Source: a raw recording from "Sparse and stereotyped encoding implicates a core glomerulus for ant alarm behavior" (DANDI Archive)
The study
The authors image calcium in the antennal lobe, the first smell centre of the brain, in living clonal raider ants (Ooceraea biroi). They ask how alarm pheromones are represented across its glomeruli and how alike this is between individuals.

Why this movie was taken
It is one of many recordings, in the unilateral alarm pheromone set, in which ants receive alarm pheromones; paraffin oil is the dataset's negative control. It was not chosen for what it shows and may be uneventful. A worker 97-104 days into adulthood expresses GCaMP6s in olfactory sensory neurons (ObirOrco-QF2, 15xQUAS-GCaMP6s; also ie1-DsRed); their axons end in the glomeruli and brighten as calcium rises. 3% 6-methyl-5-hepten-2-one is given from 2.3 to 7.3 s. Two-photon imaging of the right lobe; up is lateral, right is anterior, though the picture may be rotated or mirrored. 40 volumes, about 1.2 s apart, 0 to 47.18 s; 0.385 µm per pixel. Left: fluorescence, dim planes brightened. Right: largest dF/F among planes against the first two volumes, black 0% or less, white +167%; falls are hidden. Both project 8 of 33 planes (35-140 µm deep, 15 µm apart), so depth is lost and structures between planes can be missed. Sideways shifts were corrected, but not bleaching or depth drift; movement can cause speckle, patches or bright edges on the right. No glomerulus is labelled.

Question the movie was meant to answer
Does fluorescence in the antennal lobe change around the odour pulse, and if so where, when and for how long?

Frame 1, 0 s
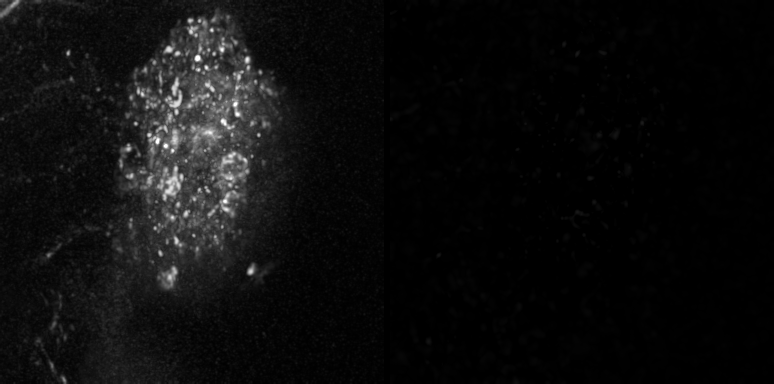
The olfactory sensory neurons of this worker's antenna send their axons into the antennal lobe, where they end in glomeruli, small knots of neuropil in which they synapse onto projection neurons and local interneurons. In insects generally, neurons expressing the same odorant receptor converge on the same glomerulus, so an odour is read out as a set of active glomeruli. When an odorant opens receptor-Orco channels, the neuron fires, and spikes reaching its terminals open voltage-gated calcium channels; GCaMP6s there brightens as it binds that calcium. Because only the sensory neurons carry GCaMP6s, the movie reports the lobe's input, not its output. The test is which terminals respond to 6-methyl-5-hepten-2-one, an alarm pheromone, and for how long.

The lobe is now at rest, before odour. Resting GCaMP6s fluorescence outlines it as an elongated mass packed with bright puncta, probably axon varicosities and tangled terminals, with a few ring-like profiles that suggest axons wrapping the rims of single glomeruli. The faint strands outside it may be axons or tracheae. The dF/F map is nearly empty, with only scattered weak specks, but this volume is half of its own baseline, so that emptiness cannot rule out steady spontaneous firing.

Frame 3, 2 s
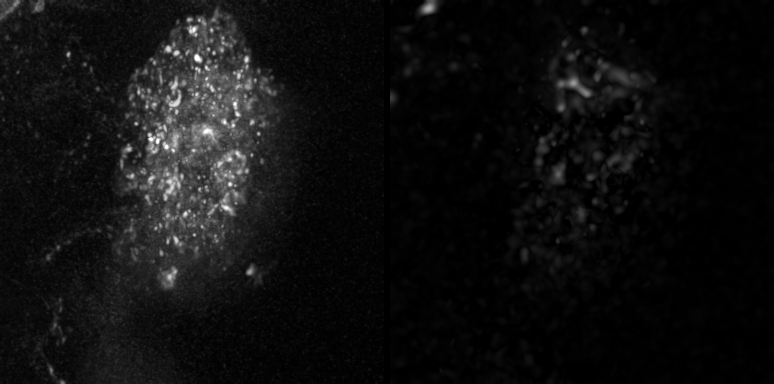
The ant's brain has most likely shifted in depth just as the odour pulse begins, so this first change cannot yet be read as a sensory response. In the third volume, at about 2.4 s, dF/F rises in many places at once: moderately in a branched streak and a broader band near the lateral end of the lobe (if the stated orientation holds), and weakly in patches through the rest. Resting structure changes with it: several ring-like profiles and puncta fade while others sharpen, the strands outside the lobe dim, and a spot appears far from the lobe. Tissue sliding through the imaging planes explains all of this, perhaps driven by muscle contraction.

Odour-evoked calcium entry could be hidden in the lateral signal, but the valve had opened only about 0.1 s earlier and odour must still reach the antenna. A true response should fill and persist in compact, glomerulus-sized areas.

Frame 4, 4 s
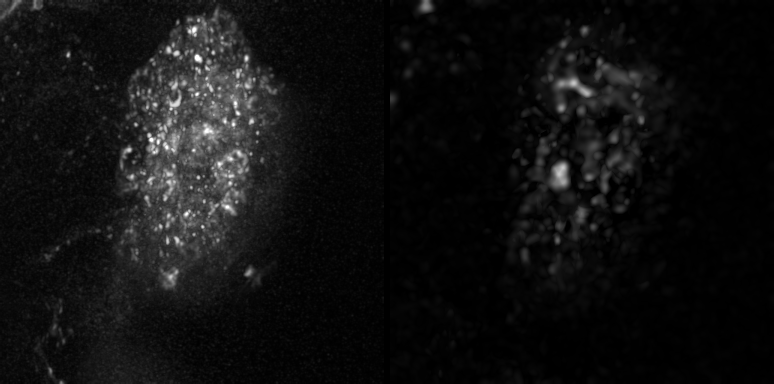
The lobe is still sliding in depth about 1.3 s into the pulse, and this movement probably makes most of the new bright patch. The patch lies midway along the lobe, toward its posterior side if the orientation holds. It was faint one volume ago and is now strong and about 9 µm long, the size of a small glomerulus. However, the bright cluster of resting puncta that lay there has mostly gone, so much of the patch's fluorescence may come from tissue that was not in this plane at baseline. The branched lateral streak and the rest of the lobe also brighten clearly in the same step.

Sensory terminals taking up calcium would brighten one glomerulus without replacing its resting structure. In similar recordings from this species, the first five volumes serve as the baseline because responses are not typically detected before then (PMC11265976). A rise that is faint at 2.4 s and strong by 3.6 s is therefore early for odour, although a small real response inside the patch cannot be excluded.

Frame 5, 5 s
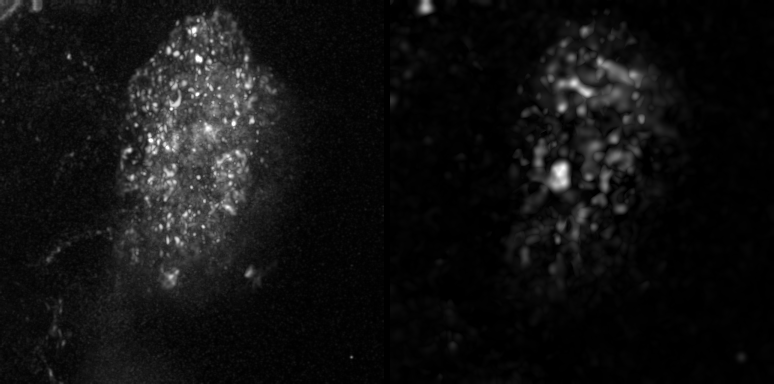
The tissue keeps sliding about 2.5 s into the pulse, and the posterior mid-lobe patch brightens in step with it. The patch and the rest of the lobe both gain about two fifths in this volume, while resting structure moves further from its 0 s pattern. Calcium entering one glomerulus would be expected to pull away from its surroundings, so the shared gain favours displacement. The patch stays compact and in the same place, which is also what a glomerulus-sized structure sliding into the plane would do.

The oblique band near the lateral end strengthens clearly, and the branched streak beside it gains about a quarter. The spot far from the lobe has brightened again. These sites could include some active axons, but a single depth shift explains them together. GCaMP6s rises over hundreds of milliseconds, so calcium entry that had begun by now could still be hidden under the movement.

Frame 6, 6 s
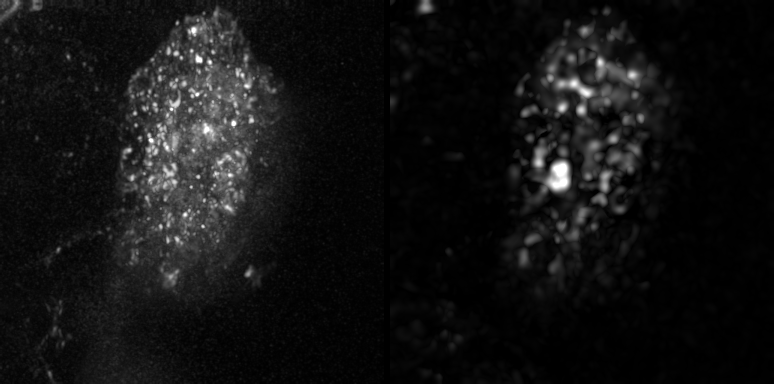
The lobe's depth shift is still growing about 3.7 s into the pulse, so the rising signal in the posterior mid-lobe patch cannot be credited to its sensory terminals alone. The patch gains about two fifths, twice the fraction gained by the rest of the lobe, and much of its core reaches the top of the dF/F scale, which can hide more. That local excess would fit calcium entry into one glomerulus. Yet the resting puncta beneath it now bear little resemblance to those at 0 s, so new tissue at this depth would produce the same excess.

The branched streak keeps strengthening, and the oblique lateral band roughly holds while its anterior end brightens. The ring-like glomerular profile in the anterior mid-lobe remains dimmer than at 0 s. New curved profiles at the lobe's posterior edge also point to continuing movement, so neither the patch nor a wider response is established.

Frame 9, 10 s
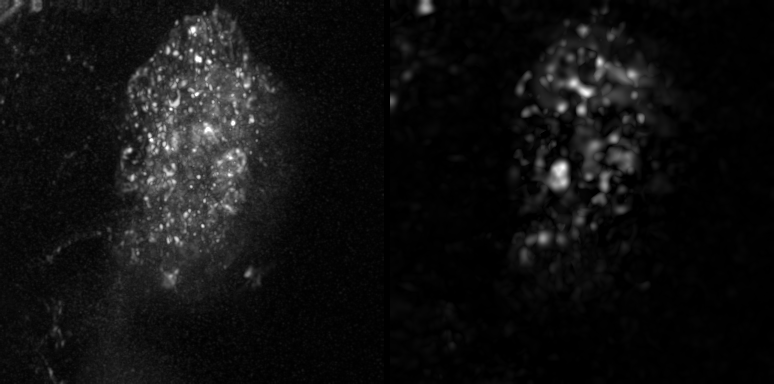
The brain stops sliding away from its baseline depth as the odour valve closes, and dF/F in the posterior mid-lobe patch falls back from its maximum. The patch is fullest at about 7.3 s and has lost over a third of its dF/F by 9.7 s. The rest of the lobe loses about a quarter over the same volumes. Terminals clearing calcium could contribute to the larger fall, but a shared fall fits a small rebound of the tissue better. The branched streak fades only slightly.

In the anterior mid-lobe, the sensory terminals outlining one ring-like glomerular profile stop dimming and begin to brighten slightly against their surroundings by 8.5 to 9.7 s. This change is small, but it starts after the movement has levelled off and late enough for delayed odour. In another recording of this ant, glomeruli answering 4-methyl-3-hexanol first brightened at about 6 to 7 s, so a lag of several seconds after the nominal start is plausible here. A small spot toward the medial end brightens only at 9.7 s and remains isolated.

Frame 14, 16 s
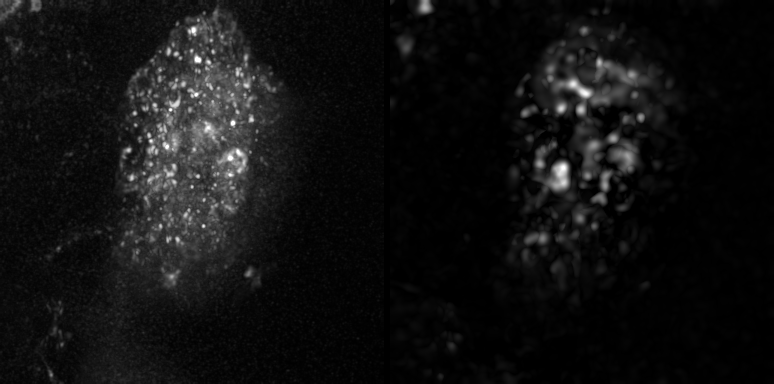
Sensory terminals around one glomerulus in the anterior mid-lobe are probably taking up calcium, now that the lobe has held nearly the same displaced position for several seconds. Their ring of GCaMP6s fluorescence, roughly 10 µm across, brightens steadily from 11 to 16 s, while its immediate surroundings and the lobe's overall structure barely change. In another trial of the same odour on this ant, the same ring rises from about 8.5 s; with 4-methyl-3-hexanol it does not, although other glomeruli respond. Related work averages this species' responses over volumes 9 to 14, about the same seconds (PMC11265976). The ring also changes shape, so some local movement remains possible.

The posterior mid-lobe patch partly recovers at about 11 and 12 s, dims by 13 to 15 s and brightens again by 16 s. In the 4-methyl-3-hexanol trial, responding glomeruli took about 8 to 12 s to lose half their signal, so persistence alone does not exclude calcium. Its early rise with the tissue movement still argues for displacement, as do the persistent lateral streak and diffuse anterior signal. The small medial spot has weakened.

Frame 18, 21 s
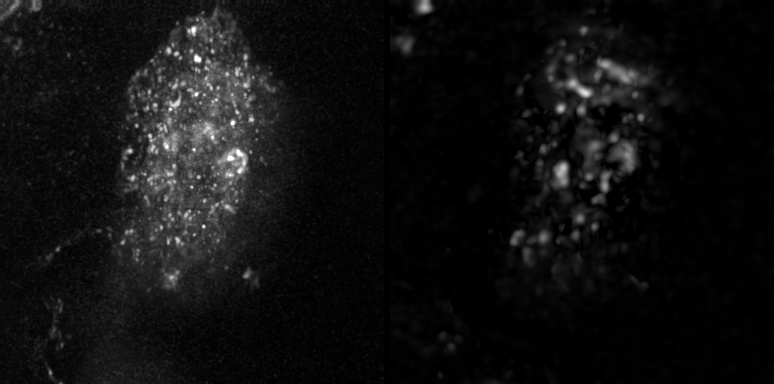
The sensory terminals of the anterior mid-lobe glomerulus probably continue to gain calcium, while the posterior mid-lobe patch changes mainly because the tissue moves. The anterior ring rises slowly through 19.4 s and is brightest so far at 20.6 s, more than a quarter brighter than when the valve closed, against steady surroundings. Such a slow rise would mean that its receptor neurons keep firing after the pulse, that odour lingers, or both. The final gain coincides with a tissue movement, so part of it may be displacement.

The posterior patch only flickers, with no lasting decline, until 19.4 s. By 20.6 s it is clearly dimmer and looks narrower. In that same volume the oblique lateral band brightens, the puncta at the posteromedial end rearrange, and the haze beside the lateral streak thins. Falls, gains and changes of shape together suggest that the tissue slid through the imaging planes. The lateral streak and diffuse anterior signal largely survive, as expected if much of the lobe still sits away from its baseline depth.

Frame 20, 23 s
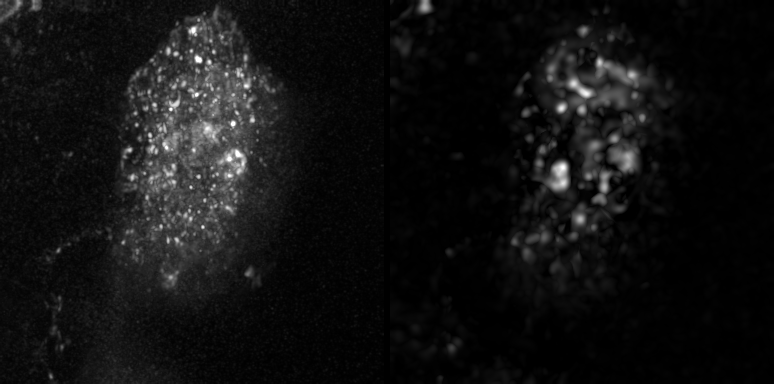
The brain is sliding back from the brief movement at 20.6 s, so the posterior mid-lobe patch regains its signal without needing new calcium. Over two volumes the patch brightens again and recovers its broad base, and haze returns beside the lateral streak. The oblique lateral band first dims and then partly recovers. Changes that undo several parts of the previous step together fit movement. A fresh burst of receptor neuron firing, more than 14 s after the valve closed, could lift the patch but would not by itself explain the rest.

The anterior mid-lobe ring stays close to its brightest level while those sites change, so the calcium gain suspected in its terminals has not simply vanished with the movement. The posterior patch therefore remains strongly raised nearly 16 s after the odour. Its terminals might hold calcium, but the nearly unchanged lateral streak keeps a displaced lobe the simpler explanation there.

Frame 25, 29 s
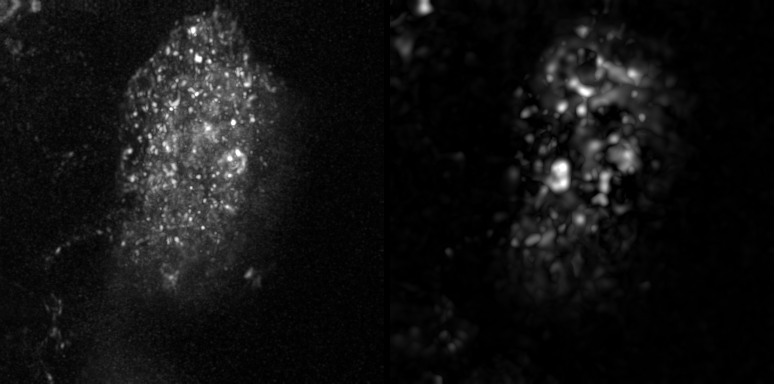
The sensory terminals of the posterior mid-lobe patch show no sign of clearing calcium almost 22 s after the valve closed. The patch keeps its outline and grows brighter by about 25 s, then holds near the top of the dF/F scale, and bleaching could not produce that gain. Receptor neurons still driven by lingering odour would be expected to weaken as it washes out, so a renewed climb fits poorly with a fading response. Terminals resting at a new depth explain it more simply, although prolonged firing is not excluded.

The lateral streak also stays almost fixed, as a settled lobe would. The anterior mid-lobe ring has slipped slightly from its brightest level and then holds, still brighter than when the valve closed. Its terminals may therefore retain calcium, although the displaced tissue around it makes the exact level uncertain. A faint strand at the posterior patch's base becomes clearer, perhaps an axon or a little more drift.

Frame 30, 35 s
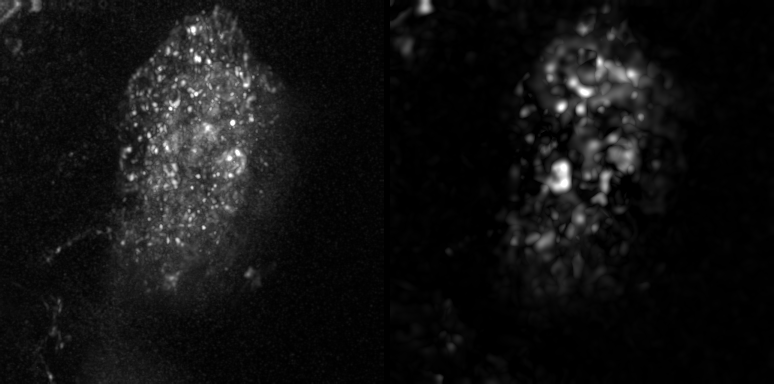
The sensory terminals of the posterior mid-lobe patch remain on a plateau almost 28 s after the valve closed. The patch stays near the top of the dF/F scale with the same outline, varying only modestly from volume to volume. Receptor neurons would have to keep firing almost steadily for so flat a signal, although odour washout, adaptation and, as known in flies, GABA-mediated presynaptic inhibition should all reduce it. Tissue resting away from its baseline depth is the simpler explanation, and the lateral streak and the spot outside the lobe also stay raised.

The anterior mid-lobe ring behaves differently. Its resting-image brightness sags slightly over these volumes, as it would if its terminals were slowly clearing calcium, although bleaching or drift could do the same. Small puncta toward the posteromedial end change shape and brightness, mostly by 34 to 35 s, without any compact area filling in; slight residual movement probably explains this.

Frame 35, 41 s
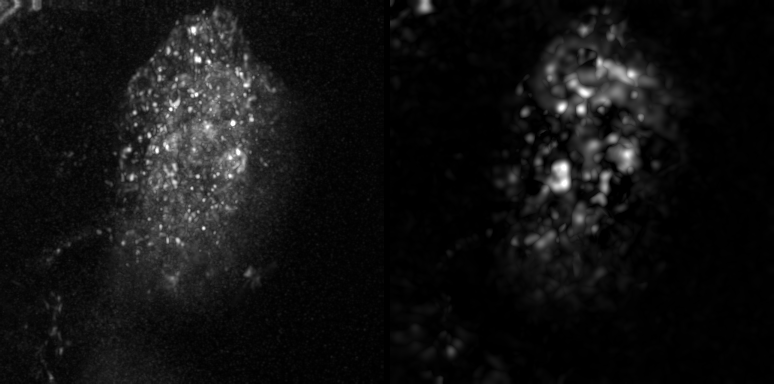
The sensory terminals of the posterior mid-lobe patch are still not returning to baseline, about 34 s after the valve closed. The patch dims by about a quarter by 38 to 39 s and recovers by 40 to 41 s, keeping its outline. A sag that reverses is not simple calcium clearance, which should carry on downward. It also looks unlike renewed receptor neuron firing, which would need a reason to dip and return so long after the odour, so slight tissue movement is the likelier cause.

The anterior mid-lobe dF/F signal gains a brighter core from 39 s, clearest at 41 s. However, the ring of GCaMP6s fluorescence there does not brighten in the resting image and stays near its 0 s level, below its earlier maximum. The brighter core therefore need not mean new firing, and faint patches at the lobe's posterior edge in that same last volume again point to small depth shifts. The lateral streak stays nearly fixed, so most of the lobe probably still rests away from its baseline depth.

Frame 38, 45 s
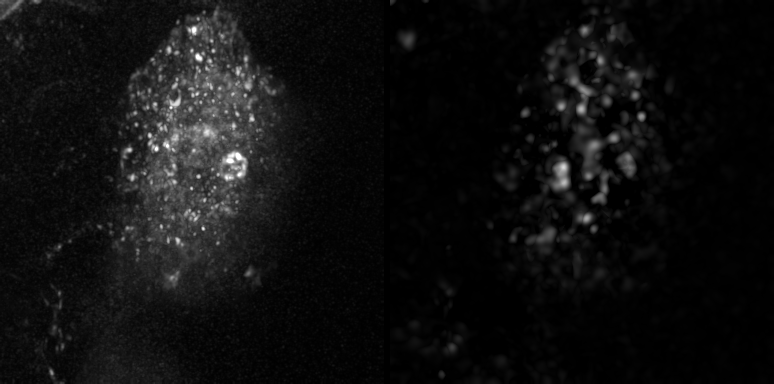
The brain has most likely slid back toward its baseline depth, removing much signal that never came from calcium. Between about 44 and 45 s, in one volume, the lateral streak loses nearly half its dF/F, the band beside it almost vanishes, the anterior mid-lobe signal shrinks to a small oval, and the spot outside the lobe nearly disappears. Sensory axons ceasing to fire would not also restore resting structure across the lobe, so the lateral signals and most of the diffuse anterior signal were movement.

Over the remaining oval, the ring of sensory terminals becomes crisp and is brighter than at 0 s, while tissue just around it is slightly dimmer. This fits a glomerulus that still holds extra calcium, although an incomplete return in depth could also raise it. The posterior mid-lobe patch dims too but stays clearly raised in the same outline, about 38 s after the valve closed. A central mid-lobe column and several puncta also survive, so the return is probably incomplete and the patch remains unproven as a response.

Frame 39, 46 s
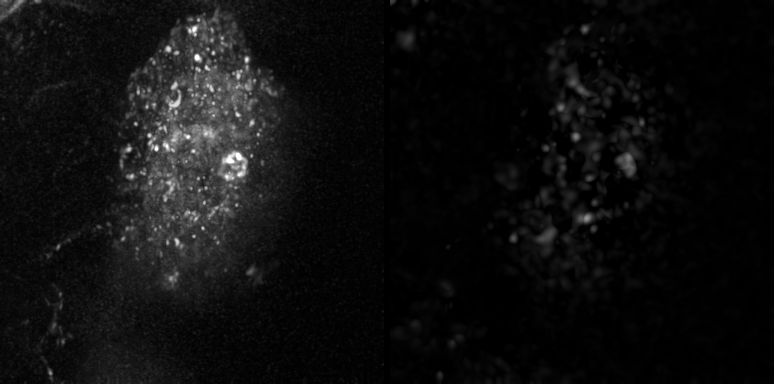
The brain has probably slid still closer to its baseline depth, and most of the signal in the posterior mid-lobe patch has gone with it. Between about 45 and 46 s the patch collapses to faint fragments, while the central mid-lobe column and many puncta fade together. In the same volume resting structure at the lobe's posterior edge returns to nearly its 0 s pattern, and some of the lost puncta beneath the patch reappear. Calcium clearing from one glomerulus, 39 s after the valve closed, would not dim so many other sites or bring that structure back, so the patch's long plateau was mainly displaced tissue. A brief odour response could still lie within its early rise, but this recording cannot separate it.

The anterior oval keeps its signal through this second step, unlike the patch, and its ring of resting fluorescence stays brighter than at 0 s. That makes it the more likely place for calcium in sensory terminals, unless this one glomerulus has not fully returned in depth.

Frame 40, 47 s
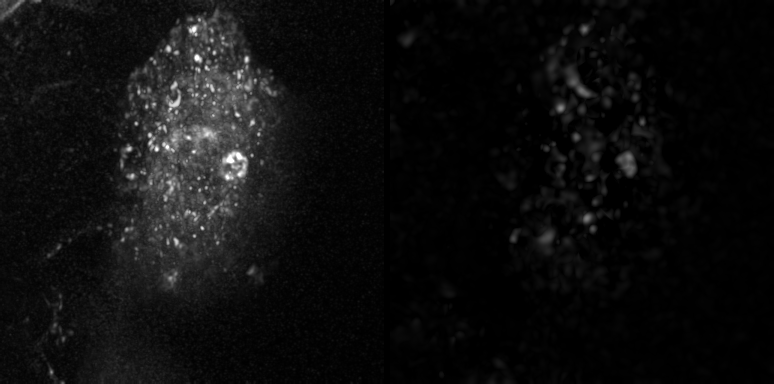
The brain has probably settled near, but not exactly at, its baseline depth. The posterior mid-lobe patch shows no renewed signal almost 40 s after the valve closed, so its loss at 46 s was not a brief slip like the one at 20.6 s, at least for one more volume. A short curved streak near the lateral end strengthens slightly while some puncta fade, which fits small residual shifts better than coordinated firing.

The anterior oval is nearly unchanged at roughly 45% dF/F, over a sharp ring of sensory terminals brighter than at 0 s. Its brightness began to rise only after the pulse, and the same ring rises in another trial of this odour on this ant, so a slow, lasting calcium response in one glomerulus is the best candidate here. A slight depth mismatch could still contribute.

For the question asked, the largest change, the posterior patch, began with tissue movement and ended with its reversal. The anterior glomerulus probably responded late and for tens of seconds, but one moving recording cannot establish its strength or duration.

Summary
Olfactory sensory neurons carry odour signals from the antenna to glomeruli, where spikes admit calcium into their terminals and brighten GCaMP6s. At 0 s the lobe's dF/F map was nearly empty. From 2.4 to about 7 s dF/F rose at many sites together while resting structure drifted away from its 0 s pattern, so the brain was sliding in depth. A compact posterior mid-lobe patch, about 12 by 9 µm, climbed in step with this shift, was fullest at about 7.3 s and partly fell back. It then stayed raised, alongside a lateral streak, until about 44 to 46 s, when these signals shrank or collapsed as resting structure returned. The patch was therefore mainly displaced tissue. A quieter change occurred in the anterior mid-lobe. A ring of sensory terminals, about 12 by 10 µm, began to brighten at 8.5 to 9.7 s, rose by more than a quarter by 20.6 s against steady surroundings, and sagged slowly. It was brighter than at 0 s once the tissue had nearly returned.

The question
The movie answers only partly. Fluorescence did change around the pulse, but the strongest change, the posterior patch, began with the movement and vanished with its reversal, so it is not good evidence of odour input. The better candidate is the anterior ring: comparing 7, 12 and 21 s shows it brightening after the nominal pulse, and 46 and 47 s show it still raised after the patch has gone. In another trial of the same odour on this ant, the same ring brightens from about 8.5 s; with 4-methyl-3-hexanol it does not, although other glomeruli respond from about 6 to 7 s. A late, sparse and long-lasting response of one glomerulus to 6-methyl-5-hepten-2-one is therefore likely but not proven. Depth movement leaves its size and duration uncertain, and no paraffin oil trial was available for comparison.

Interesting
1. The brain appears to move at about pulse onset and mostly return nearly 40 s later. A smaller movement occurs at about the same moment in the other trial of this odour. The ant may respond to the valve or air flow, or the timing may be chance; the nominal onset seems early for odour itself. I am fairly confident of the movement, but not of its cause. Blank and paraffin oil trials with simultaneous filming of the body would test this.

2. Some resting profiles are rings, most crisply in the anterior mid-lobe at 47 s. Sensory terminals may concentrate at a glomerulus's rim, as in honeybees; confidence is moderate. Staining axons and synapses in fixed brains could distinguish rims from axon bundles or other cells.

3. The anterior ring rises over about 12 s and outlasts the pulse by tens of seconds. In this ant, glomeruli responding to 4-methyl-3-hexanol lose half their signal in about 8 to 12 s, so slow decay is usual here, but a rise this slow suggests lingering odour or continued firing. Confidence is moderate that calcium contributes and low for its duration. Repeated trials in dense volumes registered in depth, with a calcium-insensitive label in the same axons, would separate calcium from movement.

